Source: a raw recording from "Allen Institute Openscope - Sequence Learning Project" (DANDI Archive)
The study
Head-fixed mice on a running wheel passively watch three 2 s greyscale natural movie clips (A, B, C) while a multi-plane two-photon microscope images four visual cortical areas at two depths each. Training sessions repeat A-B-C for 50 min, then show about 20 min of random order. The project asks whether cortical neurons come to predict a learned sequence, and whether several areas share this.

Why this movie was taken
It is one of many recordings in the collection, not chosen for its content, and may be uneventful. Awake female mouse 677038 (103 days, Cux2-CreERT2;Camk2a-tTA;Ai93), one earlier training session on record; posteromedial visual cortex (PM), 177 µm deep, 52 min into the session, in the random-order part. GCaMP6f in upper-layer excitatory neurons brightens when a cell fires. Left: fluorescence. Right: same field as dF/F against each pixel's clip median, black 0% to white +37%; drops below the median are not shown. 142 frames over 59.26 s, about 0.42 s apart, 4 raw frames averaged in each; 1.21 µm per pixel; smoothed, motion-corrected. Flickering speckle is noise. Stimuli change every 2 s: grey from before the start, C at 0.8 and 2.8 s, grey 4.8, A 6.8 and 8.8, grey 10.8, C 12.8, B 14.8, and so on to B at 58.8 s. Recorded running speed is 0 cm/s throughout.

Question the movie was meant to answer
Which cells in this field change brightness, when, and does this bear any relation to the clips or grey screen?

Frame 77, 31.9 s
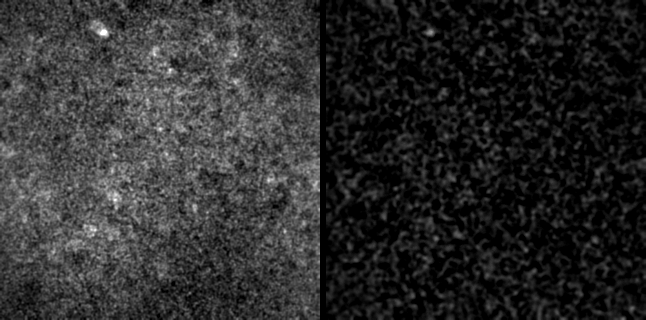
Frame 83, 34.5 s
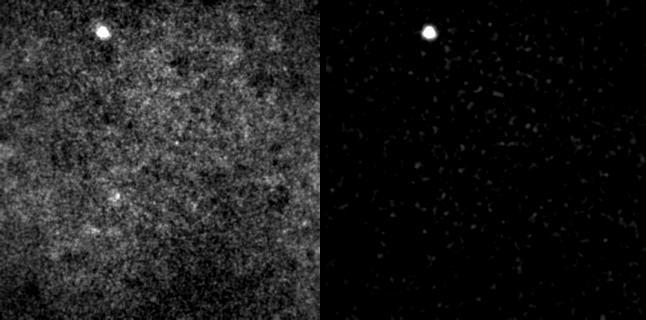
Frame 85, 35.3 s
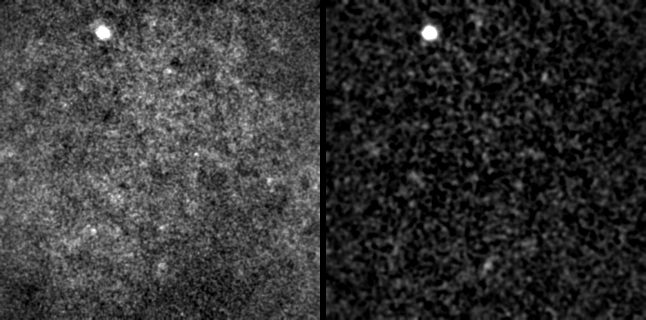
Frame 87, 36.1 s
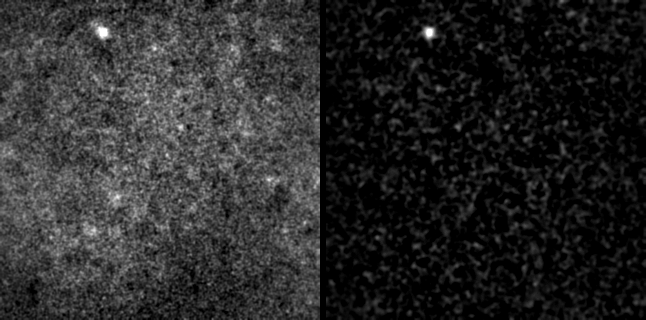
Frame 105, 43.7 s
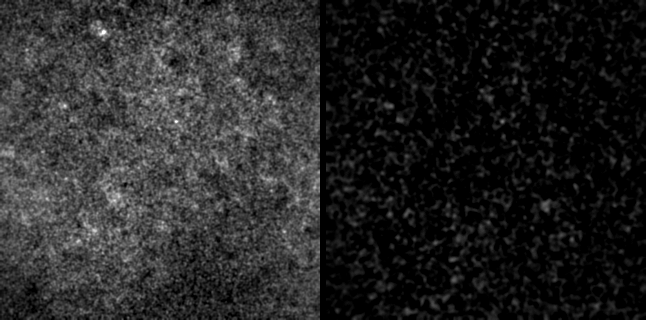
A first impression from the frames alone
A late-A neuron is probably raised in three successive A presentations after none in the first four. The notes credit this cell with two late-A responses (42.0 and 48.3 s). A soma-sized rise at the same place is also visible at 30.3 s, 1.5 s into the A that began at 28.8 s, and the 48.8 s patch matches too. It would then have responded late in the last three A's of the clip, and nothing comparable is seen there in the sampled late-A frames at 8.4, 10.1 and 20.2 s. The edge neuron fires 0.5–1 s into each A, so the two cells may mark successive moments of one clip. Inference: the response may have been recruited during the minute, through changing gain, plasticity or arousal. The 30.3 s rise is weak and there are only seven trials.

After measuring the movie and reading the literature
Mouse visual neuron answers one clip erratically
One neuron in a mouse higher visual area brightens only in the later part of one film clip, clearly on three of seven showings and probably weakly on the first as well, so its two big late responses are better read as showing-to-showing variation, perhaps partly shared with its neighbours, than as recruitment by learning.

Said first: the tests that would settle the claim, all A showings of the session in order with pupil and gaze, cannot be run here, and one test I could run came out partly against my reading. This is one cell, seven showings.

A neuron in the posteromedial visual area of a resting mouse brightens only in clip A. Four of its four events lie 1.2 to 1.5 s after A begins, none in B, C or grey. An edge neuron answers seven of seven A's at 0.6 to 1.0 s, and this cell peaks later in four of four, so the two mark successive moments of the clip, as the first reader suggested.

The first reader's main claim was silence in four A's and then three responses. The three are real; the weak one at 30.3 s survives twelve choices of region. The silence is doubtful. At 8.0 s, in the first A, there is a small event of right place and timing, matched by 2 of 3,888 random regions. It falls between the stills examined. It lasts a single frame and weakens with other regions, so I hold it as probable. The order is weak, marginal, none, none, weak, strong, strong, and the trend is not significant (p = 0.17). Trends in 37 clip-locked regions from six movies are no commoner than chance.

Variable gain with fixed timing is therefore the best account; its cause is untested. Against a purely private cause, the other 28 active regions respond more on the showings where this cell does (rho 0.79, p 0.048), so shared state may contribute; I withdraw an earlier flat-population result. Against a simple shared cause, the edge A cell does not follow it (rho -0.07) and a C cell does the opposite, answering four consecutive early C's and none of the last six. That run also hints at slow change rather than independent noise.

In the one other recording of this field, 13 days later, the soma is present and silent in ten of ten A's; strong responses would have been seen, weak ones perhaps not.

The three largest responses are those where A followed C, the trained junction. They are also the last three, and the other A cell disagrees, so I give this 5%.

Display averaging or motion did not create the large events: implanted one-pixel shifts are recovered and none are found. Display saturation makes their size a lower bound.

No paper on this dataset was found. The nearest opened, PMC8397750, already describes movie responses in V1 as episodes precise in time and unstable in gain. What is left is one ordinary PM example.

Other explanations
1) Shared gain, arousal or network state as the main cause (about 15%). For: covariation with 28 other ROIs, rho 0.79, p 0.048; opposite change in the C cell. Against: edge A cell unrelated (rho -0.07) and smallest (5) at the A where this cell is largest; running 0 throughout; no population rise over A's. Pupil absent.

2) Recruitment by plasticity within the minute (about 4%). For: the two largest of seven are the last two. Against: probable response on the first A, trend p 0.17, trends no more common than chance in 37 ROIs, A already shown about 500 times. The 0 of 10 result 13 days later does not test minutes.

3) Sequence context, A after the trained predecessor C (about 5%). For: the three A's after C are the three largest (1 in 35 by chance). Against: these are also the last three, fully confounded; noticed after looking; edge A cell gives 8, 5, 15 after C against 16, 26, 5, 12 otherwise; at 13 days A's after C give z 2.5, 1.2, 0.4, though the 2.5 is that movie's highest frame, also its best template match (0.37).

4) Gaze shifts could produce misses; untestable, folded into the variation.

5) Artefact or noise: under 2% for 42.0 and 48.3 s, about 5% for 30.3 s, about 15% for 8.0 s.

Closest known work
Nearest: PMC8397750 (Xia 2021; opened, passages read). Same: mouse excitatory neurons answer repeated natural movies in sparse episodes, precise in movie time, stochastic and unstable in gain, with high trial-to-trial variability. Differs: V1, GCaMP6s, 30 trials per session, emphasis on weeks. Left as new: one PM cell, seven showings of a 2 s clip in random order; no new principle.

PMC8397766 (opened, passages). Same: movie-response peaks appear and disappear independently; not explained by eye movement or arousal. Differs: V1, across sessions.

PMC9481246 (opened, passages). Same: responses to repeats of a movie change, much of it tied to pupil and running, which supports rival 1. Differs: population similarity, Neuropixels.

PMC10849505 (opened, passages). Same: sequence training, L2/3 two-photon, decodable drift between blocks of a session. Differs: gratings, V1.

PMC10619982 (opened, passages). Same: movie-fields in AM-PM neurons. Differs: Neuropixels, long movie.

PMC7018721, PMC12803279: abstract openings only, not opened.

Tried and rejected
Withdrawn: my earlier statement that mean field activity in A is flat. That ROI list over-split one bright soma and was mostly inactive points; with 28 spaced active ROIs excluding the target the mean covaries with it. Rejected: lateral motion (with implanted-shift control); neighbour contamination; common gain with the edge A cell. Adaptation by time since the last A does not fit by inspection: the third A came 10 s after the second and was empty. Consistent enhancement after C at 13 days: not found. A rank test on window means gave p 0.026 for A, weaker than the event test. Positive control for cell matching at 13 days: the matched edge cell gives four A events at 0.7-0.9 s and one in B; the matched C cell gives an event 0.7 s into C but also one each near the end of two C's (best of nine small position shifts, so approximate).

